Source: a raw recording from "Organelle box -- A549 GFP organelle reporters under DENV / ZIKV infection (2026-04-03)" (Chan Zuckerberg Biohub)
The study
Live A549 human lung adenocarcinoma cells, each well carrying one GFP-tagged organelle marker, were imaged in 3D on a spinning-disk confocal in two uninfected wells, one dengue-virus well and one Zika-virus well. The collection allows organelles to be compared across these conditions over time.

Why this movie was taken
It is one of 16 uninfected control fields for this marker, from well A2; nobody selected it for what it shows. Left panel: GFP-tagged NCLN, an endoplasmic reticulum marker, as a maximum projection that may not span the whole cell depth, shown with gamma 0.7; the brightest parts can saturate. Right panel: label-free phase of the same field, one plane, reconstructed from brightfield. There is no nuclear, membrane or infection channel. Scale 0.352 µm per pixel. Only 4 frames, at 0, 6, 12 and 18 h after the first frame, so cells can move, divide or detach unseen between frames. Time 0 is the start of filming, which the archive places a few hours after virus was added to the infected wells. Bleaching, drift and focus are not corrected. Fields of one well may overlap.

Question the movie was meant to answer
Without virus, what do the cells and their NCLN signal look like over 18 h, and what, if anything, changes, as a baseline for the infected wells?

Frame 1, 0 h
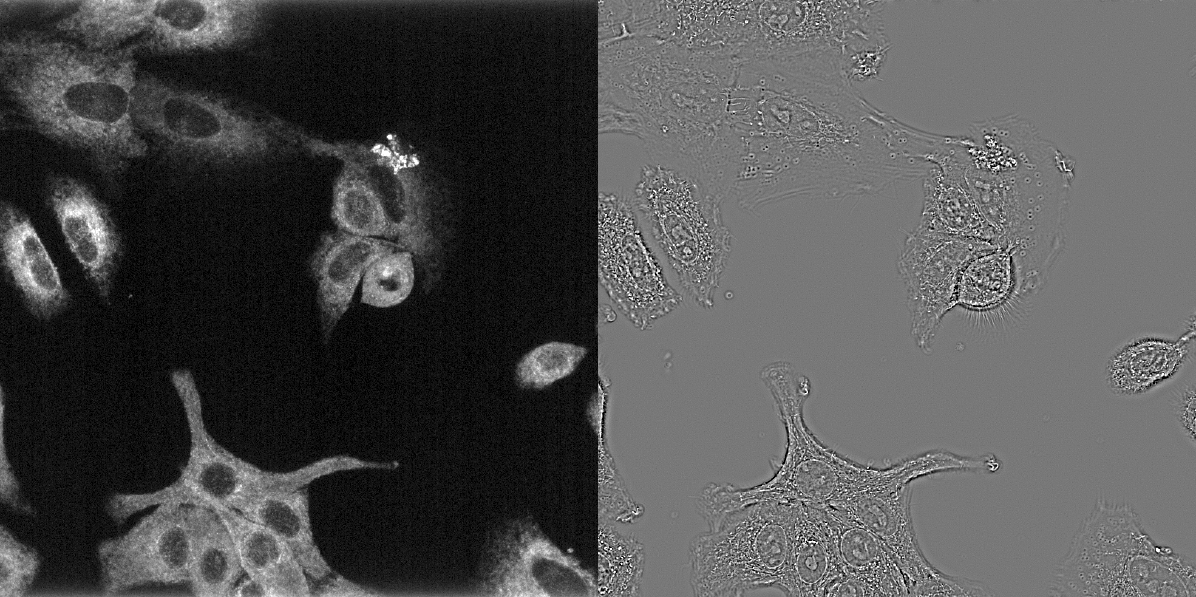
These uninfected A549 cells are spread epithelial-like cells whose endoplasmic reticulum (ER) is reported by GFP-tagged NCLN (nicalin). From other work, NCLN is a membrane protein that joins NOMO and TMEM147 in the BOS complex of the ER translocon, where ribosomes insert multi-spanning proteins (PMC9630114). Dengue and Zika viruses make their polyprotein at the ER and remodel its membranes into replication sites, so this field sets the baseline for ER layout without virus.

The ER now looks like that of healthy interphase cells: NCLN fills the cytoplasm, is densest around the nucleus, thins toward the flat margins, and leaves the nuclei dark, with a faint rim in places where the ER continues into the nuclear envelope. The two compact elongated cells look brighter than their broad neighbours, perhaps because their ER is stacked in a thicker cell body, though expression may also differ. The culture is sparse, with cohesive islands, and the lower one extends long protrusions into open space.

In the central island one rounded cell, about 20 µm across and fringed by fine fibres like those left by retraction, has NCLN surrounding a small, irregular dark centre, as if ER were excluded from condensed chromosomes. It is probably in or near mitosis, but without a DNA marker detachment stress remains possible. An intensely bright granular cluster sits at the opposite end of the same island, over 40 µm from the rounded cell, and coincides with coarse granules in phase. It may be debris or autofluorescent vesicles rather than normal ER, and nothing links it to the rounding.

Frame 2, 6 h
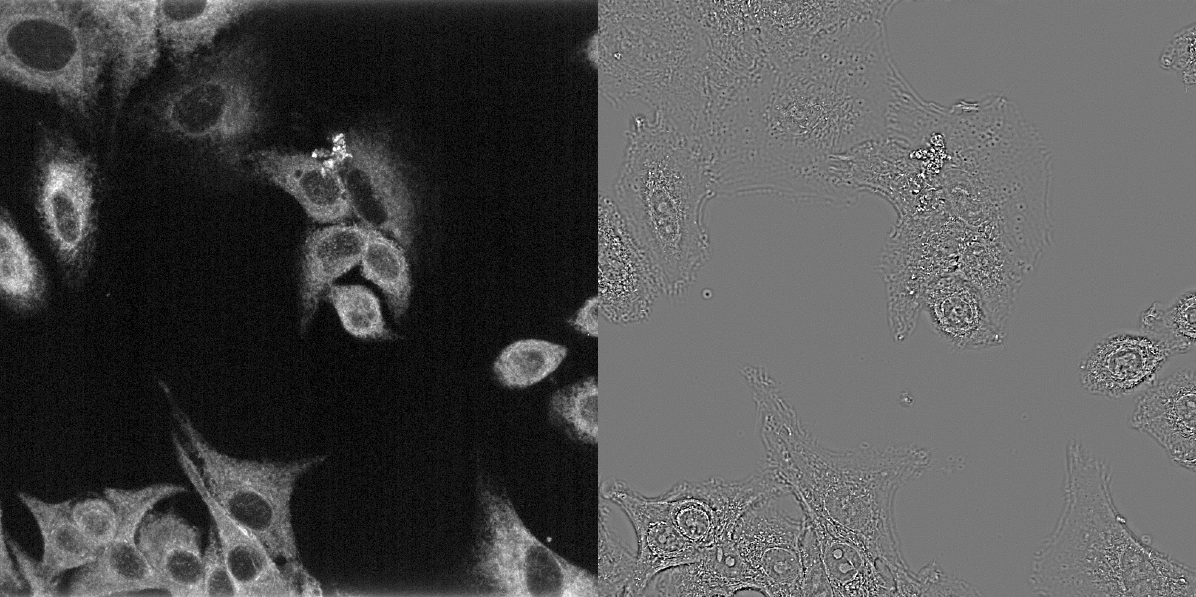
The rounded cell has probably divided. Its island now has one more cell than before, and two neighbouring interphase-looking cells lie near where it was, each with NCLN around a dark nucleus. The lower one is still compact and bright, about 24 µm long, as if not fully respread. Division itself fell between frames, so a neighbour moving in remains possible.

The lower island has reorganised. Its stout upper arm has given way to two thin, tapering processes of neighbouring cells lying side by side, its long slender side arm has shortened to a broad-based point, and a gap has opened between cells. This suggests adhesions releasing and reforming as these motile cells crawl. A small round cell with a bright NCLN ring is now nestled among them, either rounded up or partly enclosed by a neighbour.

The granular cluster has shifted about 13 µm after allowing for field drift, while staying over the upper cells of the central island. It is therefore probably attached to or inside a cell rather than loose debris, and its position on the island is not fixed.

Despite this movement, NCLN remains cytoplasmic and perinuclear, with no obvious new ER clumping in most cells.

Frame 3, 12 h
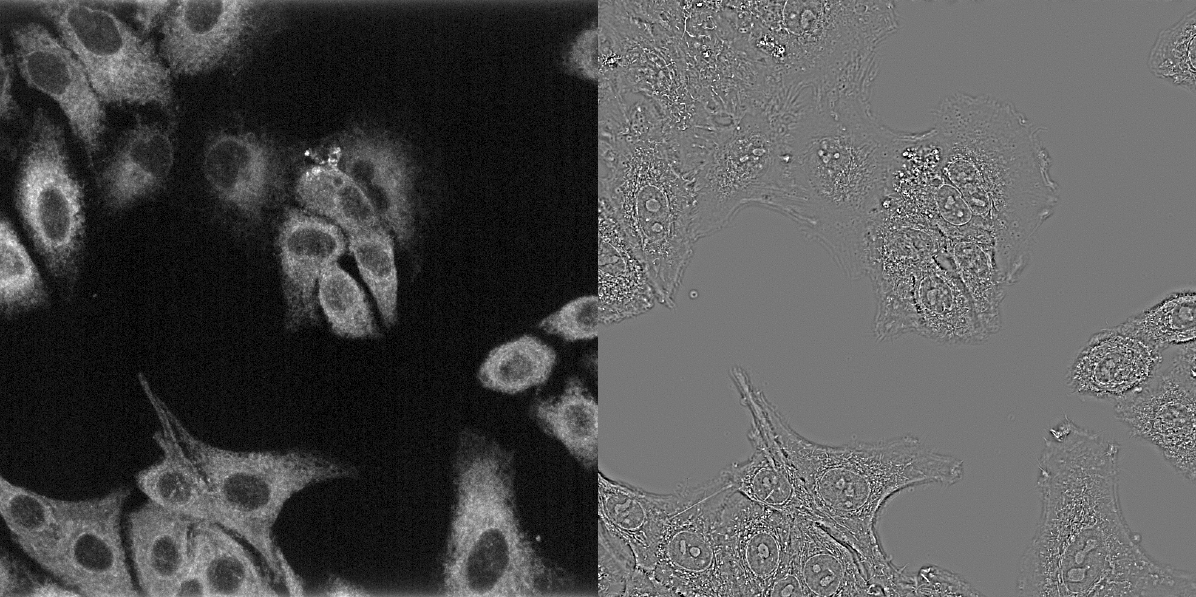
The flat, dim cell between the upper-left group and the central island has probably divided. In its place sit two smaller cells with similarly weak NCLN, their nuclei facing each other and their ER massed on the outer sides. This mirrored layout suits sisters that have rebuilt nuclei and parted, though mitosis fell between frames and a neighbour may have moved in. If they are sisters, each inherited the parent's low NCLN signal.

The upper-left group may hold another sister pair: where one cell had a nucleus of roughly 340 µm², two narrower cells with smaller nuclei now lie side by side along a straight border. A cell entering from beyond the field edge could look the same.

The central island still shows five cell bodies, but its broad, dim cell now has two dark lobes in place of one long nucleus. It may hold two nuclei, one folded nucleus, or one partly covered by a neighbour. The compact lower cell has lengthened from about 24 to 31 µm and is dimmer per area although its summed NCLN is not lower, which fits spreading after division. The granular cluster fluoresces much less, while coarse granules persist in phase.

In the lower island, the round ringed cell can no longer be identified; it may have flattened. Most cells keep a perinuclear, outward-thinning ER, so growth and crawling are changing cell number and shape more than ER layout.

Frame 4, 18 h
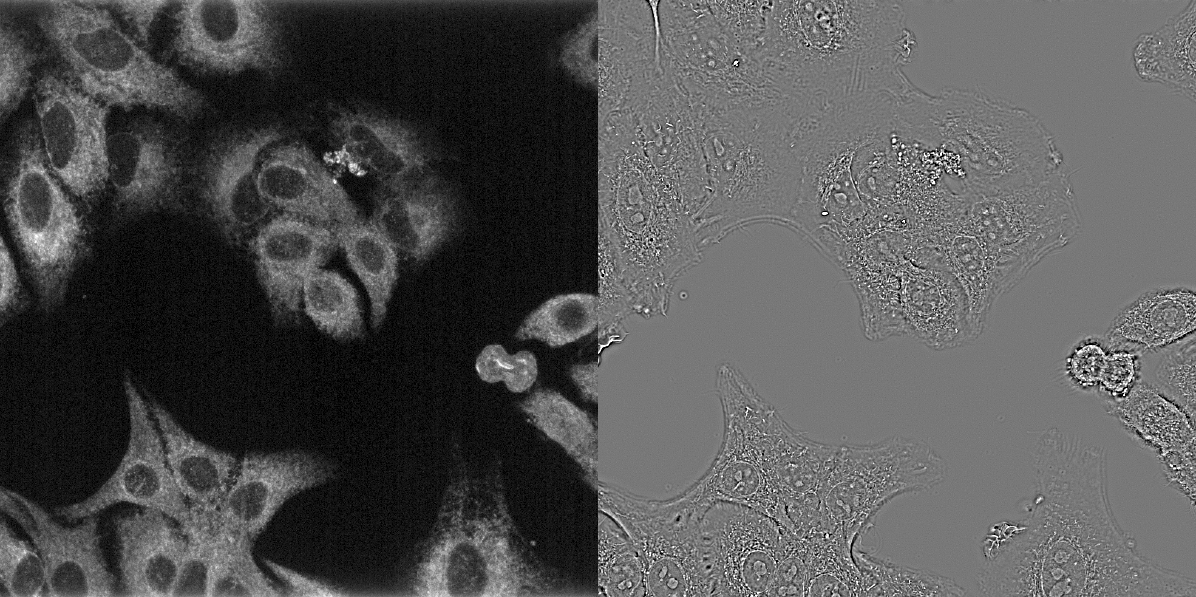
The compact oval cell at the edge of the right-hand group has entered cytokinesis: two rounded, refractile lobes now joined by a furrowed neck. This is the clearest division so far, and it follows growth, since the cell's footprint had enlarged by about 40% between 0 and 12 h. NCLN fills both lobes without the usual large dark nuclei. A bright streak about 8 µm long runs through the neck, nearly along the division axis, and shorter bright bars lie within the other lobe and at the first lobe's far edge. In other cells ER membrane is laid onto the chromatin as the nuclear envelope reforms (PMC6286407), which could explain some bars; the streak may instead be ER caught between the daughters. Without a DNA marker this is unresolved.

Two dim cells now occupy the place of the central island's broad, dim cell. It has probably divided too, perhaps before 12 h, when its nucleus already looked two-lobed. One presumed sister from 12 h has joined this island as the other stays near the upper-left group. The granular cluster has only partly re-brightened, to about a third of its 0 h signal.

The lower island has one more cell in its fan: two nuclei lie where one larger nucleus was, so division is likely, though rearrangement remains possible. The lower-right cell's ER has thinned to sparse strands within its lamella.

Most interphase cells keep a perinuclear ER, so this baseline must allow for mitotic and spreading-related changes.

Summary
NCLN sits in the membrane of the endoplasmic reticulum (ER), where, from other work, it helps insert multi-spanning proteins (PMC9630114). In these uninfected A549 cells it marks an ER that is dense around a dark nucleus and thins toward the flat margins, from 0 to 18 h. The cells kept growing and crawling around this stable layout. A rounded cell in the central island at 0 h was probably two cells by 6 h, and a flat, dim cell beside that island probably two by 12 h; a large upper-left cell may also have become two by then. The island's broad, dim cell had a two-lobed nucleus at 12 h and was replaced by two cells at 18 h, when the lower island's fan also gained a cell. At 18 h a compact oval cell at the edge of the right-hand group, which had enlarged beforehand, was caught in cytokinesis, its NCLN filling both lobes. Only this last division was seen directly. Meanwhile the lower island remodelled its protrusions and rearranged its cells. One daughter-like cell lengthened and dimmed per area without losing summed signal, so NCLN brightness probably depends partly on cell thickness.

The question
Partly answered. Without virus, most cells at all four times are attached and spread, with perinuclear, outward-thinning NCLN and no lasting new clumps. In other work, Zika and dengue viruses instead gather ER into large perinuclear clusters (PMC10754076). What changes here is cell number, shape and position, plus the ER of dividing cells: a ring around a dark centre at 0 h (probably mitotic) and two filled lobes with bright streaks at 18 h. The bright granular cluster is already present at 0 h, so such spots need not mean infection. Mean NCLN signal over the brighter cell area also falls by about 13% over 18 h, and it declines in other uninfected fields too. Bleaching, flatter cells or true loss could each contribute, so a small dimming in an infected well would not by itself mean infection. The movie cannot give division rate, losses or true NCLN level: six-hour gaps hide events, cells enter and leave the field, and brightness is uncorrected. This is one field without a matched infected comparison.

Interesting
1. The dividing cell at 18 h has a bright NCLN streak about 8 µm long through its neck, nearly along the division axis, with shorter bars elsewhere in its lobes. They could be ER trapped at the division site or packed beside reforming nuclei. Bright NCLN patches also appear in rounded, mitotic-looking cells of another uninfected field, so local ER stacking in division may be normal. The streak is clear, its meaning uncertain. Minute-scale 3D imaging with DNA and microtubule markers would decide.

2. The dim cell's presumed daughters at 12 h are both dim, as are the two cells replacing the island's broad, dim cell at 18 h. NCLN level may be passed on, or flat cells may simply hold thinner ER. Confidence is low to moderate. Lineage tracking with volume-integrated GFP and a cell-volume dye would separate these.

3. The granular cluster stays with the central island for 18 h but shifts across its upper cells. Its fluorescence falls to about a sixth by 12 h and recovers to only about a third by 18 h, while the phase granules persist. It could be autofluorescent lysosomes, engulfed debris or aggregated NCLN; bleaching may explain the overall fall and focus or granule movement the partial recovery. Its persistence is well supported, its identity unknown. LysoTracker, spectral imaging, untagged cells and full-depth stacks would test this.

